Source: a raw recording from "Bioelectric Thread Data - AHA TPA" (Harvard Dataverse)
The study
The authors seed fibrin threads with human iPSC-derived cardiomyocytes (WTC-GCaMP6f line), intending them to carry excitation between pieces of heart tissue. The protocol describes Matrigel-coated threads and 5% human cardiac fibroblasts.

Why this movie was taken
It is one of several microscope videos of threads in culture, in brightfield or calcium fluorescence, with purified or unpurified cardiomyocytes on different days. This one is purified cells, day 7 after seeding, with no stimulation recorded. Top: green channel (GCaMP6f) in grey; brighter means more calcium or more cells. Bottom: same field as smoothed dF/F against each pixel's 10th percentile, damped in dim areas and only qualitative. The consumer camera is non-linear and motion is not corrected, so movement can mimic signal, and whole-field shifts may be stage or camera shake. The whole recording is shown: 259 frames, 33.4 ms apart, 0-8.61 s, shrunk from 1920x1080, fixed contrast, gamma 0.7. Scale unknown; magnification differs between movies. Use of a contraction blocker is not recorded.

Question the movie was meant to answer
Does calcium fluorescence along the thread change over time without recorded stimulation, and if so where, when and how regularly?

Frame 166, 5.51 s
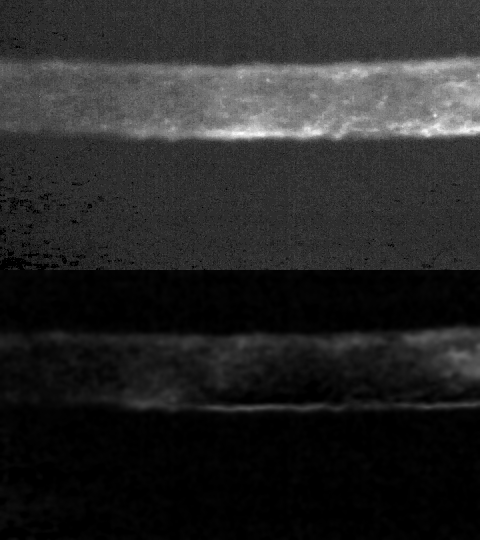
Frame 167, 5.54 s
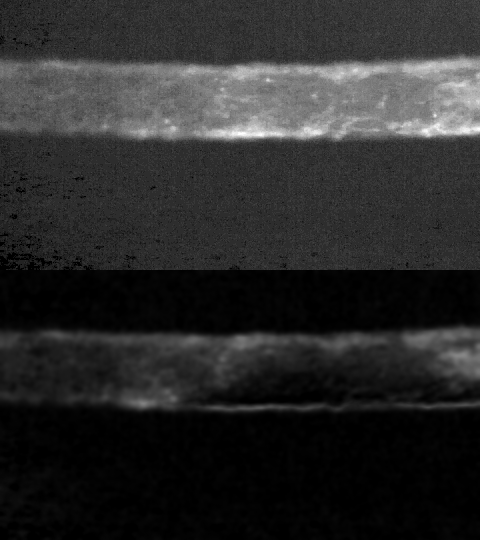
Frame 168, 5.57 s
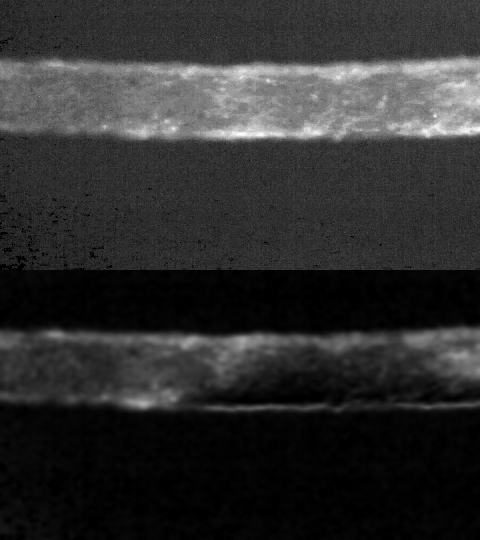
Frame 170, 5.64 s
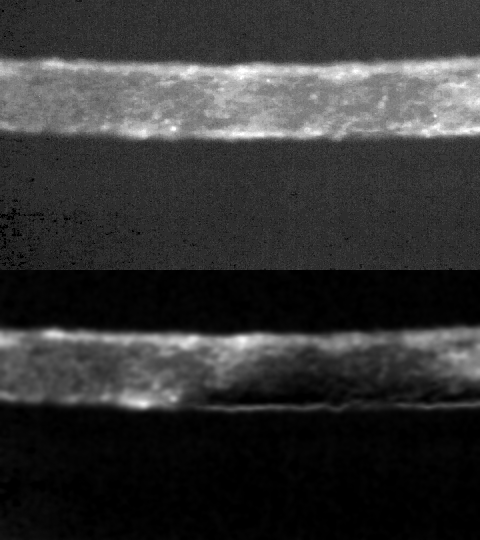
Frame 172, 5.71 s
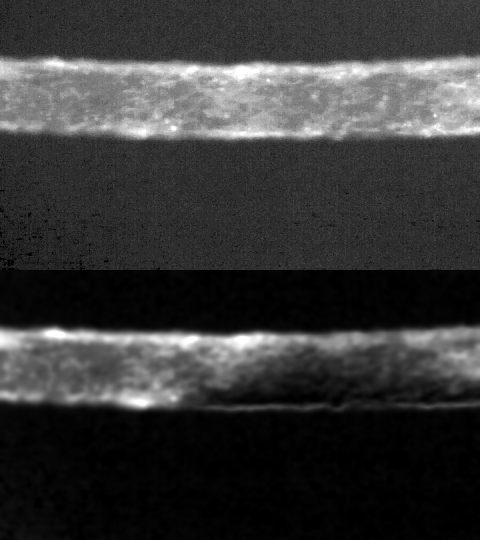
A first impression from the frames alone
Calcium recovery is far more dispersed along the thread than activation. Seen: onset crosses the field in about 65 ms (about two frames), but the bright end peaks near 5.77 s and the dim half near 6.04-6.11 s. Half-decay comes near 6.2 s and 6.7 s respectively, and the last signal sits at the far dim end (6.64-7.24 s). Recovery keeps the order of activation, but the spread grows from about 0.07 s to about 0.5 s. Known: regional differences in SERCA, store release, action potential duration or indicator load can stretch calcium transients. Inference: cells on one thread may differ strongly in maturity or calcium handling. If action potential duration follows, a thread meant to carry excitation would have uneven refractoriness, which can favour block or re-entry at faster rates. Camera non-linearity, movement and different resting brightness could exaggerate the difference but are unlikely to create such a shift in peak time alone.

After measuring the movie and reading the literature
Calcium falls unevenly along a beating heart-cell thread
In the one beat filmed on this one lab-grown thread of human heart cells, the calcium rise crossed the field in about 0.1-0.16 s but the fall was spread over about half a second, because the end where the beat first appeared had a shorter calcium signal than most of the rest.

This rests on one beat of one thread, and none of four other threads shows the same size of effect. No voltage, pacing or repeat beat exists, so the cause cannot be tested.

A fibrin thread seeded with human stem-cell-derived heart cells makes one spontaneous beat. The first reader said calcium rises almost together along the thread but recovers over half a second, in the order of activation, with the far dim end last.

The core holds. After correcting about 5 pixels of movement, the 10% rise spreads over 0.10 s, the 50% rise over 0.16 s, peaks over 0.33 s and half-recovery over 0.49 s. A synthetic thread with one waveform everywhere and the real movement gives only 0.018 s through the same code. The growth is three- to fivefold, not sevenfold.

Two details change. The far end is not last: a mid-field patch along the lower side half-recovers at 7.00 s, later than the far end. And the far end is not the unusual part. Signal width is about 1.0 s over the left two-thirds and about 0.7 s at the right end, where the beat is first seen; 11 of 12 right-end tiles fall below the left's 5th percentile, and one does not.

Simple artefacts do not explain it. The spread survives three assumed camera curves and slower sampling, and a comparison immune to static brightness distortion. Slow indicator kinetics predict longer signals where they are larger; instead width falls with signal size in the middle and right thirds, and the gap remains at matched signal size. That same relation leaves a rival open: dim-responding patches may contain light from several layers. Movement through focus is also uncorrected.

Mechanism is inferred. The late tail at the far end is not slower, which disfavours slower calcium pumping there and fits a longer plateau or poorly synchronised release. Uneven refractoriness and re-entry cannot be judged.

In other threads, half-recovery spreads were 0.05-0.14 s in interior bands; the unpurified day 5 film was poorly registered. A cruder, uncorrected pixel measure gave larger spreads in three of them, probably from edges and motion, so uniqueness is not secure.

The record does not mention it and no paper was found. The kind is known: regions of different action-potential duration, far exceeding activation delay, in stem-cell-derived heart clusters (PMC4700458). New here is only the calcium version on a thread, in one beat.

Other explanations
1. In-plane movement: peaks near 6.4 s, during decay. Test run: null movie gives 0.018 s corrected, 0.09 s uncorrected. Under 5% as main cause. Out-of-plane tilt or focus was not testable; about 8%.
2. Camera non-linearity or clipping: clipped pixels reached 2-7% in several bands at peak, but exclusion, three gammas and the monotone-invariant test leave the spread. Under 5%.
3. GCaMP kinetics broadening large transients: predicts width rising with dF/F. Came out against: rho -0.06 over all tiles, -0.75 and -0.82 within the middle and right thirds, and the difference remains at matched dF/F. Slight positive rho (0.16) in the left third. About 7%.
4. Mixing of cell layers or out-of-focus light from cells firing at different times: could lengthen rise and plateau, and fits longer width where dF/F is low. Not testable in widefield. About 15-20%.
5. Slower SERCA away from the right end: disfavoured, since the late tail is not slower at the left, though the mid-field tail is similar to the right end's. About 10%.
6. Gradient of action-potential duration and refractoriness, as the reader suggested: no voltage, no early stimulus; about 25%, may overlap with the best explanation.

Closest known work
Nearest: PMC4700458 (opened, passages read): optical mapping of 32 human ES-derived cardiomyocyte clusters; neighbouring regions of long and short action potentials differing by about 100 ms while activation was typically under 15 ms, and APD shortening did not follow later activation. Same: recovery far more dispersed than activation in one stem-cell-derived tissue. Left as new: calcium rather than voltage, on a fibrin thread, about 0.5 s spread in one unpaced beat.
PMC9917890 (opened, passages read): sheep left atrium; calcium decay differs by region and pacing site while baseline APD80 does not differ significantly. Regional calcium recovery as here, but adult animal tissue; shows refractoriness cannot be read from calcium.
PMC6004416 (opened, passages read): stem-cell cardiomyocytes on fibrin microthreads, Fluo-4 onset delays at 2-3 regions for conduction velocity. Same preparation type; passages read report no regional decay.
PMC10932571 (opened, passages read): GCaMP6f micro heart muscles of the same parent line; kinetics (cAPD30, cDecay30) not measurably changed between whole tissue and sub-region. Contrasts.
Not opened, search results only: PMC9732512, PMC10461967, PMC4630588.

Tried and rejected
Raw pixel maps: edges gave false times from the 5 px shift. All-active-pixel 5-95% spreads in other movies: half-recovery 0.47 s (purified day 5), 1.07 s (unpurified day 5), 0.49 s (purified day 3), 0.12 s (unpurified day 3), against 0.56 s in the main movie. On that uncorrected measure three of four look as dispersed or nearly so; but their activation spreads were also inflated (0.29, 0.70, 0.60 s), pointing to edges, motion and failed crossings, so I relied on interior bands. This weakens the claim that the main movie is unique. The lower-strip 10% upstroke at 5.07 s is a noise crossing and not used. A check failed on formatting and was rerun as a check. Near-duplicate frames 2-5 lie far from the beat. Using the pre-beat baseline gives a half-recovery spread of 0.55 s instead of 0.49 s. The whole recording is shown, so excerpting did not produce the result; pair-averaging does not change it; widefield projection through layers could contribute.

